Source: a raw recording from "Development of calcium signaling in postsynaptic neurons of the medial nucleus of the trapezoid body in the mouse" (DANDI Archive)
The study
The authors image calcium in neurons of the medial nucleus of the trapezoid body (MNTB), an auditory brainstem relay in which each neuron is driven by a giant glutamatergic synapse, the calyx of Held. Brainstem slices come from mice aged one day to three weeks, spanning hearing onset at about day 12, and are given transmitter receptor agonists or trains of electrical stimuli.

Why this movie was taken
It is one of many recordings made to compare ages and receptors. Here AMPA, an agonist of AMPA-type glutamate receptors, is applied to a slice from a female mouse at postnatal day 21. Widefield fluorescence of GCaMP (brighter when calcium rises). Left: fluorescence with fixed contrast, not corrected for bleaching. Right: change from the first 40 s, roughly corrected for bleaching (dark grey none, black -5.1%, white +15.4%); background is not subtracted. Paired light and dark edges there suggest tissue movement, slowly darkening cells may be bleaching, and horizontal bands or uniform shifts may be optical. Motion is not corrected. 100 frames, about 6 s apart (every second raw frame), 0 to 594.9 s. Drug times and doses are not stored; scale not recorded; orientation may be rotated or mirrored. The recording was not selected for what it shows and may be uneventful.

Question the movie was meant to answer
Does calcium in MNTB neurons change when AMPA is applied at this age, and if so in which cells, when and for how long?

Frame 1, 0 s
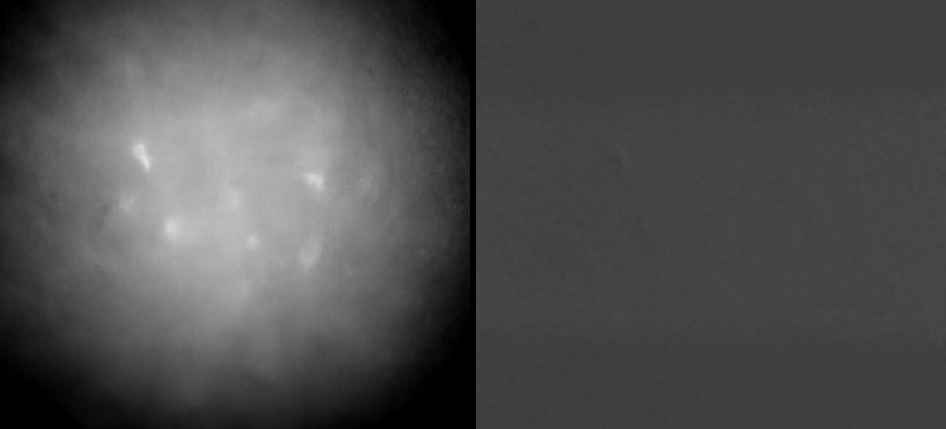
The MNTB is a relay in which each principal neuron is driven by one giant glutamatergic terminal, the calyx of Held, and in turn sends well-timed glycinergic inhibition to other auditory brainstem nuclei. Glutamate from the calyx opens AMPA receptors on the cell body, and the resulting depolarization fires the neuron. Calcium could then enter through voltage-gated channels, or directly through AMPA receptors lacking the GluA2 subunit, while pumps, exchangers and buffers clear it. At P21, about nine days after hearing onset, other work describes fast AMPA receptors and strong potassium currents that limit depolarization. Bath AMPA bypasses the calyx, so it asks how much calcium load the postsynaptic machinery still permits, although other AMPA-receptor-bearing cells could also respond.

At the start the tissue appears to be at rest. Roughly seven compact GCaMP-bright profiles, probably cell bodies, stand out from a diffuse glow that likely comes from out-of-focus cells and neuropil. Their unequal brightness may reflect expression, depth or resting calcium, and this frame cannot separate these; an unusually bright cell could also be unhealthy. The change map is nearly flat, with no cell-shaped rise; its faint broad band is probably optical. This is the baseline against which any AMPA response must be judged.

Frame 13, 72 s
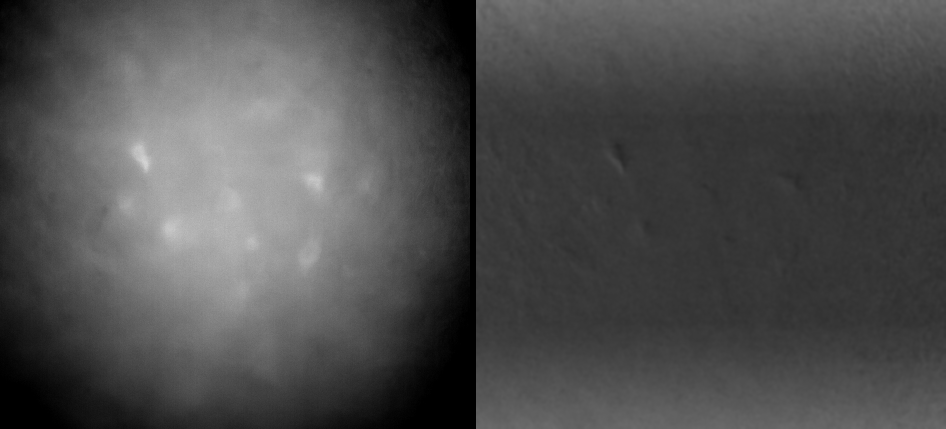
The neurons show no clear calcium response through 72 s. Each GCaMP-bright cell body keeps nearly the same brightness relative to its surroundings, and none develops a filled, cell-shaped rise in the change map. Either AMPA has not yet reached these cells, or any calcium they admit is too small or too quickly cleared to stand out against the out-of-focus glow; without the drug time, these cannot be separated. The broad bands come and go between frames across the whole width of the tissue, so they are not neuronal activity.

What does build up is a slight displacement of the tissue. From about 36–48 s, the brightest cells gain adjoining light and dark edges that strengthen by 72 s, with similar fine texture around them, as expected when the slice shifts as a whole. Perfusion flow or slow settling is the likely cause; swelling from agonist-driven ion and water entry is possible, but nothing here shows it.

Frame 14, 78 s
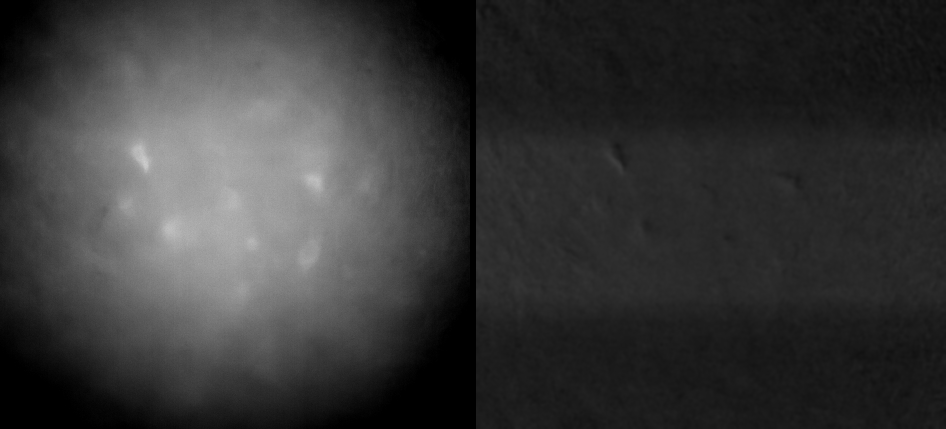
The neurons still show no calcium response at 78 s. Each GCaMP-bright cell body keeps its shape and its contrast against the surrounding glow, and none gains a filled rise or fall of its own in the change map. The tissue does look dimmer overall, most of all above and below a straight-edged central band. That is a shift in illumination rather than falling calcium, because it crosses cells, neuropil and the dim margins alike and reverses the band pattern of 6 s earlier.

The paired edges at the brightest cells are about as strong as at 72 s, so the slice has kept its small displacement without clearly moving further. If AMPA is already present, these cells are admitting too little calcium to detect here; if it has not arrived, this is still baseline. A calcium load held up by continued receptor activation should brighten the cell bodies for several frames, independently of the bands.

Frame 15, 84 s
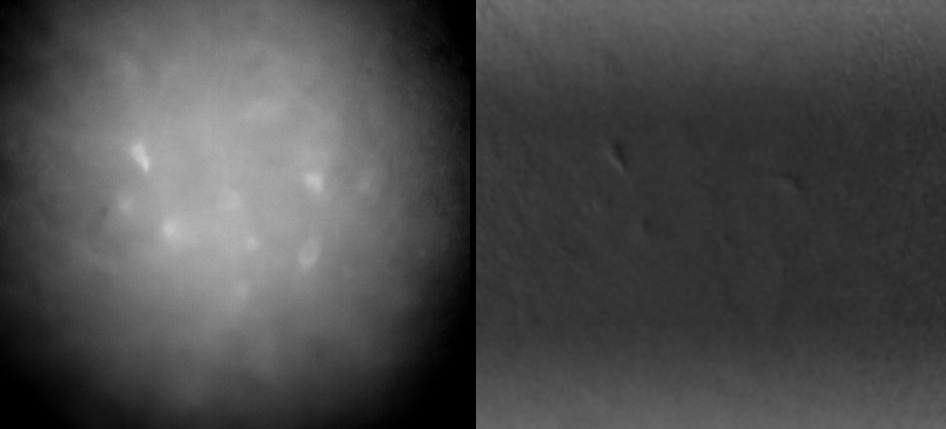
The neurons still show no calcium response to AMPA at 84 s. Tissue brightness recovers from the dip at 78 s, but most strongly toward the two opposite margins of the field and least across the middle, where the clearest GCaMP-bright cells lie. A calcium rise in MNTB neurons should instead follow cell outlines, and none of these cells gains a filled rise. Reversal within 6 s, across cells and dim margins alike, again points to illumination rather than agonist-evoked neuropil activity.

The slice keeps its small displacement: the brighter cells retain dark edges on similarly oriented flanks, with pale opposite edges where these can be resolved, and the pairs are scarcely stronger than before. That fits one shared shift better than separate calcium falls or swelling of individual neurons. Resting calcium therefore appears unchanged at this sensitivity, though a small or brief load in these cells could be missed under the out-of-focus glow.

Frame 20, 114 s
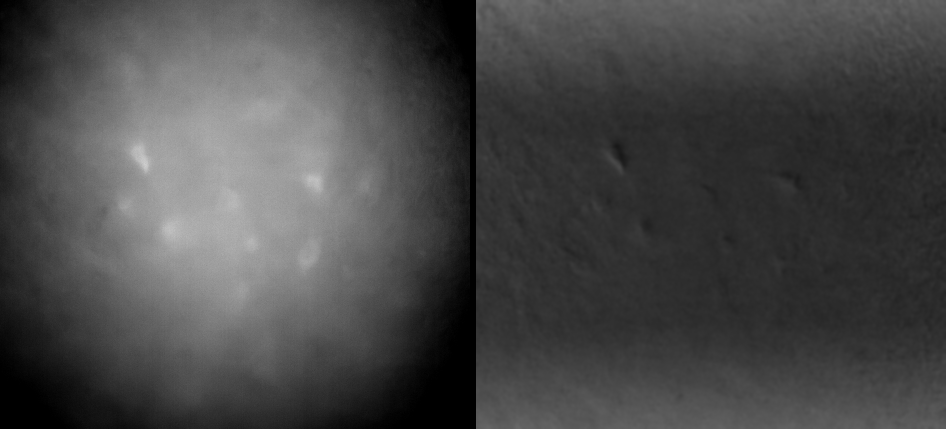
The MNTB neurons still hold calcium near its resting level through 114 s. Over these 30 s no GCaMP-bright cell body develops a filled rise, and the dimmer cells keep their contrast against the surrounding glow. If AMPA is already present, one possible reason is receptor desensitization: AMPA strongly desensitizes its own receptors, so slow bath arrival could leave only a small steady current, which potassium conductances and calcium clearance might offset. A transient lasting only a second or two could also fall between samples. If AMPA has not arrived, this is simply a longer baseline.

The slice continues to creep slightly. Edge pairs sharpen gradually at the two brightest cells and become clearer at several dimmer ones, with the same orientation, so the tissue is probably moving together rather than cells swelling separately. The light margins and dark middle now persist rather than flicker, but they still cross the whole field regardless of cell outlines, which argues against neuronal calcium.

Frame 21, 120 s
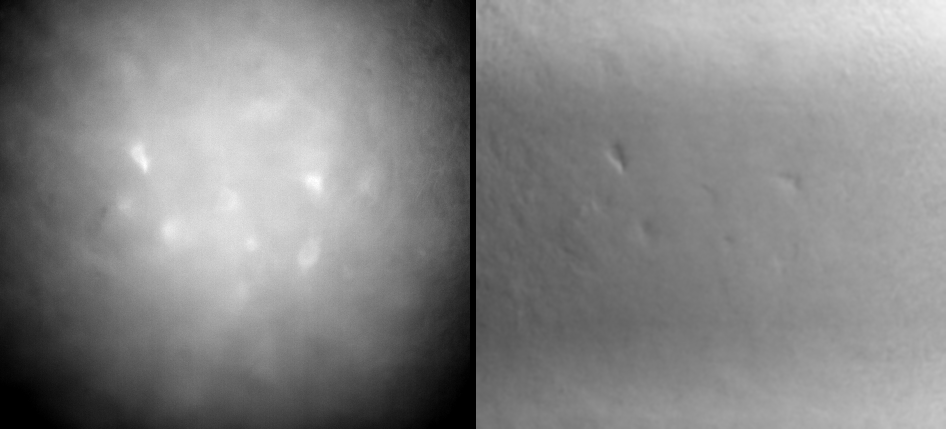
The tissue brightens abruptly, by roughly 2–12% within 6 s, but no neuron shows a calcium rise of its own. The step is the largest so far. It forms a smooth ramp, weakest at one corner of the field and strongest at the opposite corner, laid over the light margins and darker middle already present at 114 s. No cell outline appears in it. The GCaMP-bright cells gain only about 2–13% over their surroundings, broadly more where the ramp is stronger, and keep much the same edge pairs, so the slice has not clearly moved further.

A shift in illumination is the simplest explanation, because brighter excitation would scale cell bodies and the glow between them together along such a ramp. AMPA reaching many out-of-focus cells and processes could also raise a diffuse glow, but that should follow the tissue rather than slope evenly across its bright centre and dim margins. A small calcium rise in neuropil, glia or the visible somata could still be hidden within the step. Cells emerging individually from the glow would favour calcium; a slope that simply stays would favour optics.

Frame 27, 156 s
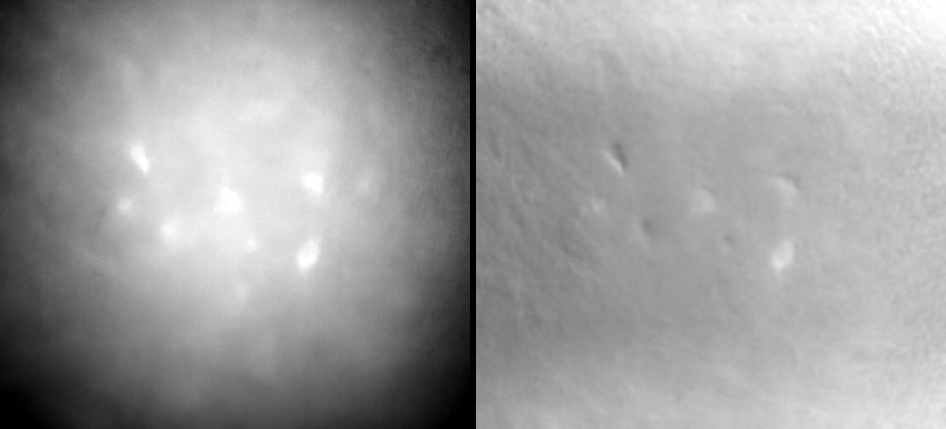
Individual MNTB neurons now raise their calcium, the first cell-specific response in the recording. The central cell fills in abruptly between 138 and 144 s, its signal above the surrounding glow rising by about 80%, and a small, dim cell to one side rises by nearly 30% in the same 6 s. A third cell begins weakly at 144 s, climbs through 150 s and is strongest by 156 s, about 70% above its earlier level, with a faint streak below it that may be a process. These rises fill cell outlines, unlike edge pairs from movement.

AMPA has probably reached the slice; other AMPA recordings from this study begin brightening at about 145–190 s. Depolarization could open the several voltage-gated calcium channels of maturing MNTB neurons (PMC3289649), and calcium may also enter through AMPA receptors, which contain little GluA2 during this synapse's development (PMC6961283). Staggered onsets could reflect depth, receptor number or potassium currents. The brightest cell and some dimmer ones still show mainly edges; weak sensitivity, poor health or a nearly saturated sensor could explain this.

The glow between cells rises by about 3% from 138 to 156 s, in step with the somata, so deeper cells and neuropil probably respond too, though illumination is not excluded. The sloping step of 120 s stays almost unchanged beneath these rises, which favours optics for that step.

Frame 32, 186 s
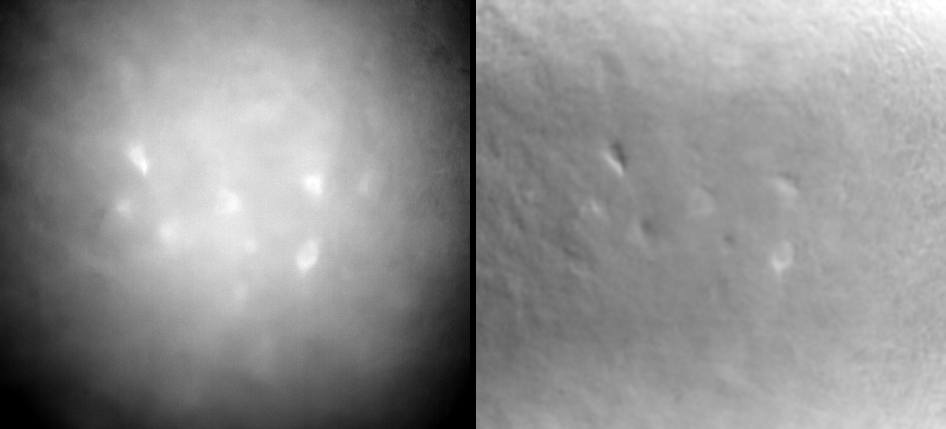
The responding neurons bring their calcium down only part of the way, and not at the same rate. The central cell falls quickly after 156 s, then levels off from about 174 s with just over half of its gain left. The later, stronger cell stays high through 162 s and declines more gently, keeping roughly three quarters of its gain at 186 s. The small side cell also keeps about 70% and is still falling. The central cell looks fainter than this in the change map because the slice keeps sliding and edges mix with its filled signal. The greyer interior of the stronger cell may be a nucleus with less GCaMP signal.

Pumps, exchangers and mitochondria are probably outpacing a shrinking influx as AMPA washes out or receptors desensitize; without the drug time, these cannot be separated. A partial fall that levels off suggests that some influx continues, or that calcium is being released as fast as it is cleared; a small focus change could also hold up the signal.

No further cell clearly joins. The diffuse glow loses more than half of its 3% rise over the same 30 s, in step with the somata, so it probably reports falling calcium in deeper cells and neuropil, although bleaching and illumination also contribute.

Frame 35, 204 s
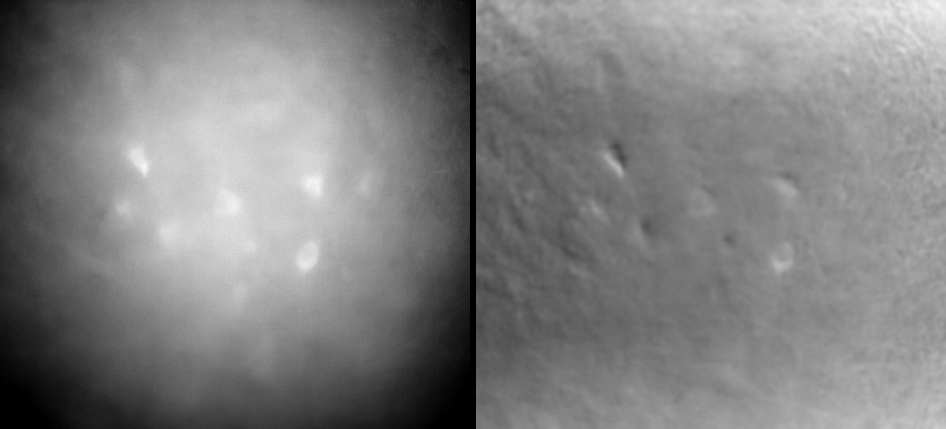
The two neurons that responded most clearly have stopped losing calcium signal. Between 186 and 204 s the later, stronger cell stays at about three quarters of its gain, and the central cell holds a little over half, neither declining further. The small side cell drifts down only slightly. A slow clearance tail should keep falling, so a plateau is better explained by a small remaining AMPA current balanced by pumps and exchangers, or by mitochondria returning calcium they took up earlier.

The partial outlines leave room for another reading: a small focus change or slight swelling after ion and water entry could also hold a cell brighter, so this plateau is weaker evidence for raised calcium than the abrupt filled rises.

No other neuron clearly joins; the remaining cells keep their edge pairs. The glow between cells has returned to about its level before the somata responded, completing a rise and fall of roughly a minute that probably includes out-of-focus cells and neuropil. The abrupt further darkening at 204 s is nearly uniform across cells and glow, so that last step is illumination.

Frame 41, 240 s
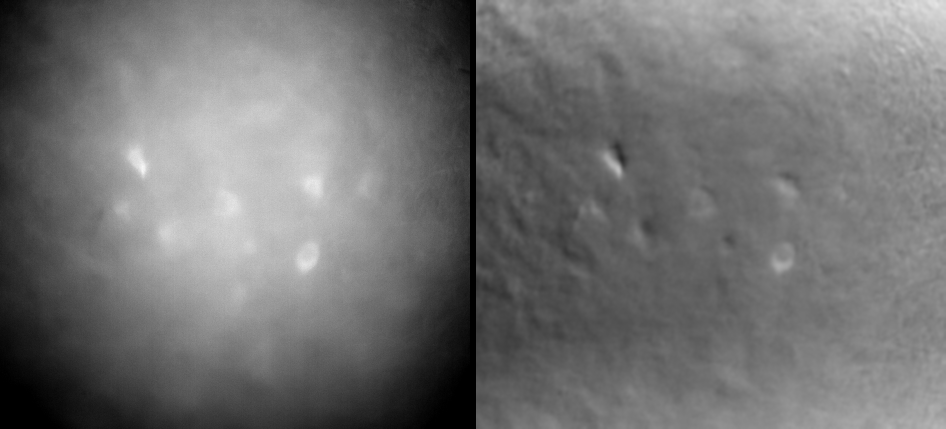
The neurons diverge between 204 and 240 s without any new abrupt calcium rise. The small side cell falls the most, to within about a tenth of its level before the response, so it has nearly recovered. The central cell stays level, still above its earlier brightness. The later, stronger responder climbs slowly by nearly 10%, in its interior as well as its lower end, while its pale rim stands out in the change map.

A slow renewed calcium load in the stronger cell is possible, for example if clearance were flagging or a little AMPA current continued. However, the brightest cell, which had not responded, climbs by about as much over the same period, mainly along one edge as its outline changes, and the diffuse glow does not rise with either. That makes movement or refocusing at least as likely as calcium, and a change in cell volume remains possible.

The slice continues to creep, since the edge pair at the brightest cell sharpens and the texture beside it coarsens. The broad darkening at 240 s covers cells and the glow between them alike, so it is better read as illumination or bleaching than as calcium falling below rest.

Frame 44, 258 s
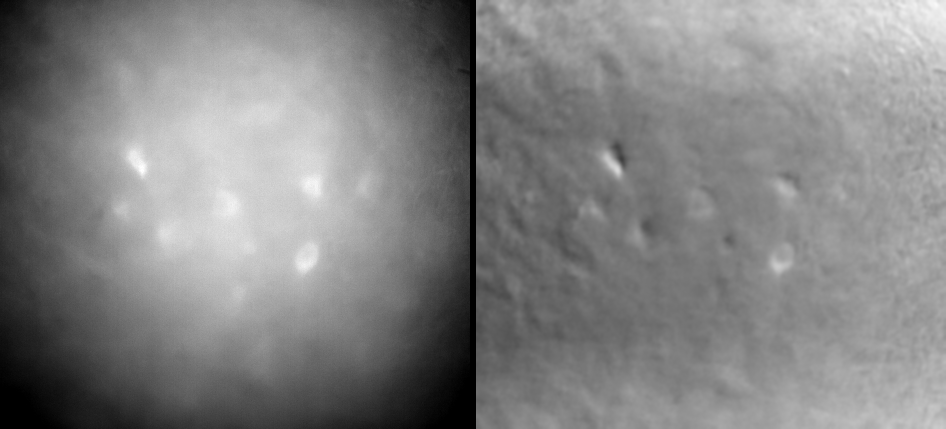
The neurons reach a plateau, with no new calcium rise through 258 s. The later, stronger responder levels off after its slow climb, keeping its pale rim and brighter lower end. The central cell holds its partial elevation, and the small side cell stays slightly above its earlier level. The central cell looks slightly paler at 258 s, but the glow around it lifts too, so this is not a second response.

The slice is still creeping, at least as fast as over the preceding half minute, although the edge pairs look alike from frame to frame. Slow brightness changes in single cells must therefore be read with care, because a cell can slide into or out of focus.

The tissue brightens gradually from 246 s, across cells, glow and margins together. Bleaching cannot reverse in this way, so illumination now explains the 240 s darkening better than bleaching does.

The two clear responders have now stayed brighter than before their response for over 100 s. A calcium excess held by balanced influx and clearance would do this, as would a lasting focus or volume change. If AMPA is still present, desensitized receptors and potassium conductances are probably keeping further calcium entry below detection.

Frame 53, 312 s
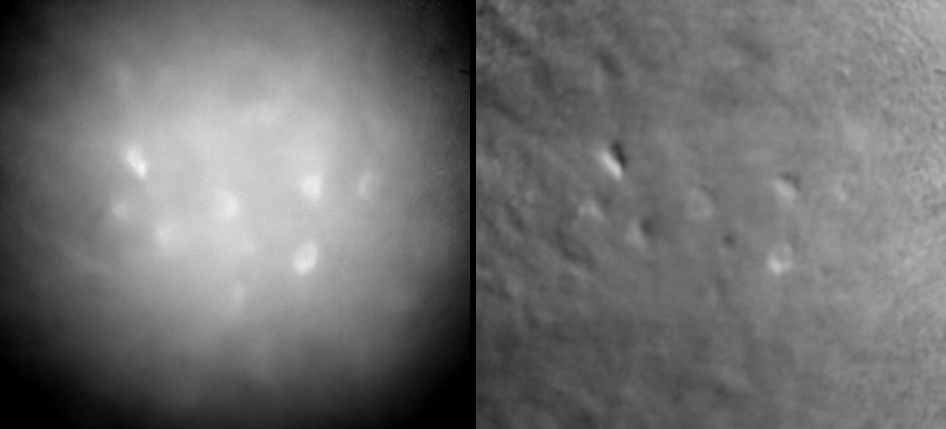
The neurons show no new calcium rise between 258 and 312 s. Both clear responders dim by a few percent, but so do two bright neighbours that never responded clearly, so bleaching or focus drift explains this better than calcium clearance. Measured against those neighbours, the two responders are still brighter than before they responded. They may therefore be holding some extra calcium through a small sustained AMPA current; a lasting change in focus or cell volume remains possible.

One small profile between these two appears as a compact dark spot. It is a small GCaMP-bright cell or process that has been fading steadily since the recording began, to about half its starting brightness, and it did not drop when the others responded. It is probably slipping out of focus or bleaching rather than falling below its resting calcium. A dim cell near the margin meanwhile brightens gradually, as expected if a tilted or sinking slice brings other cells into focus.

The slice creeps on slowly. The light margins vanish at 264 s, return by 270–276 s and fade again by 312 s across cells and glow alike, so they reflect illumination rather than neuropil calcium.

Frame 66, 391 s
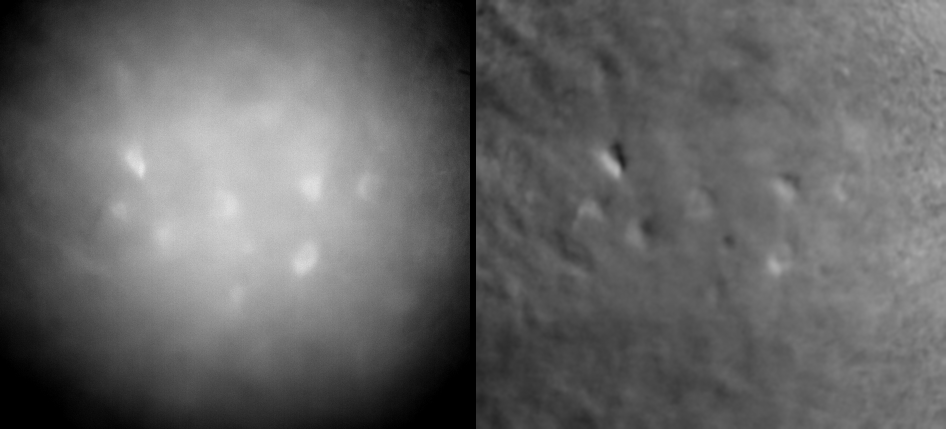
The two clear responders dim slowly, but at the same pace as bright cells that never responded clearly, while no neuron shows a new calcium rise. In the later, stronger responder the pale ring is clear at 324 s, weaker from 337–349 s, and by 391 s barely visible except at the lower end. Its signal above the surrounding glow falls by about 10%, the central cell's by about 8%, and two bright neighbours lose about 6–9%.

This shared loss points to bleaching or a common focus drift rather than to one neuron clearing its last calcium. The stronger cell also changes from a ring with a greyer centre to a softer, more even profile, which fits defocus. Relative to the unresponsive neighbours both responders remain brighter than before 138 s, so the ring's disappearance does not show that their calcium has returned to rest.

The small dark spot keeps fading slowly and the dim cell near the margin keeps emerging, so the plane of focus is probably still shifting. The other edge pairs persist, and tissue texture coarsens slightly, consistent with continued slow creep. The margins brighten by 324 s and fade by 391 s without following cells, again illumination rather than neuropil calcium.

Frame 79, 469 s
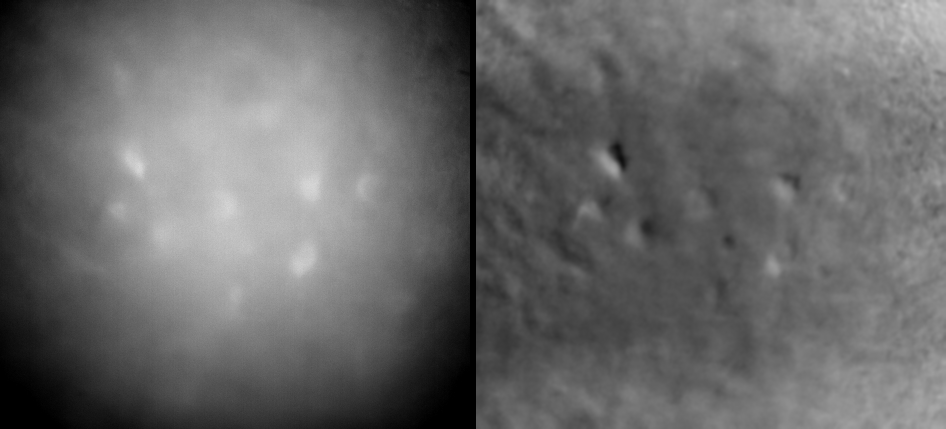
No neuron shows a new calcium rise from 391 to 469 s. The two clear responders and their bright unresponsive neighbours all lose about a tenth of their signal, so this is again shared bleaching or defocus rather than selective calcium clearance. In the later, stronger responder the last of the pale ring fades. What remains is a compact bright lower end, with a faint dark flank now more visible on the opposite side. That pairing resembles the edges at the other cells, so displacement or focus drift shapes this remnant.

Set against those neighbours, both responders are still brighter than before they responded. A small calcium excess could persist, but cells entering and leaving focus have also shifted one another's relative brightness, so full recovery can be neither shown nor excluded. No rebound or overshoot is detectable.

The central cell's faint outline and the dark spot between the two responders persist. Between 415 and 433 s the margins lighten and the middle darkens, across cells and glow alike. This pattern mostly holds afterward, but it repeats the earlier illumination shifts and does not trace neurons losing calcium.

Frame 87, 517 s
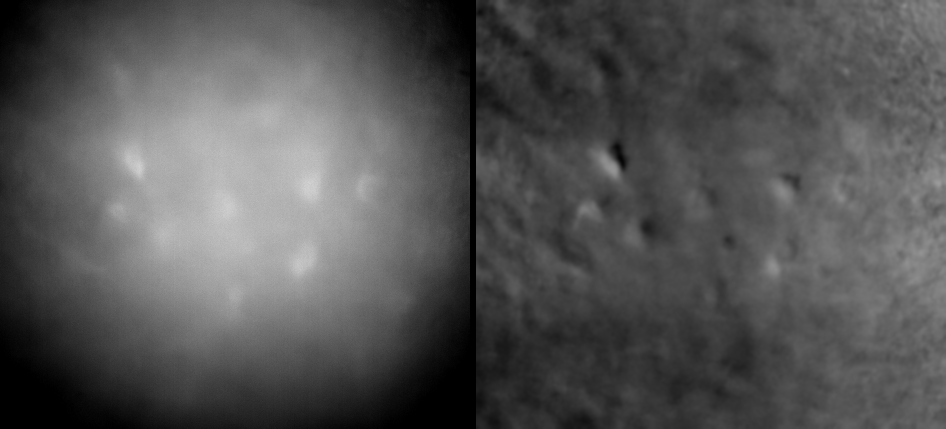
The MNTB neurons show no new calcium rise from 469 to 517 s, in either clear responder or in any other cell. Responders and unresponsive neighbours continue to dim together by about 5–10%. The later, stronger responder keeps its compact bright lower end, the central cell its faint outline, and the dark spot between them hardly changes.

More than five minutes after the filled rises, no visible cell has developed a runaway calcium load. In cultured cortical neurons, excitotoxic glutamate can cause a delayed collapse of calcium control (PMC9313431). Here the only slow climb, in the stronger responder between about 204 and 250 s, levelled off, so these cells probably kept control of their calcium. That does not mean they cleared it completely: both responders remain brighter, relative to their neighbours, than before 138 s, and shifting focus prevents a firm reading. Small changes under the out-of-focus glow could also be missed.

The glow at the two margins drops abruptly between 511 and 517 s while the middle holds, cutting across tissue regardless of cell outlines. That is illumination again, not neuropil calcium falling.

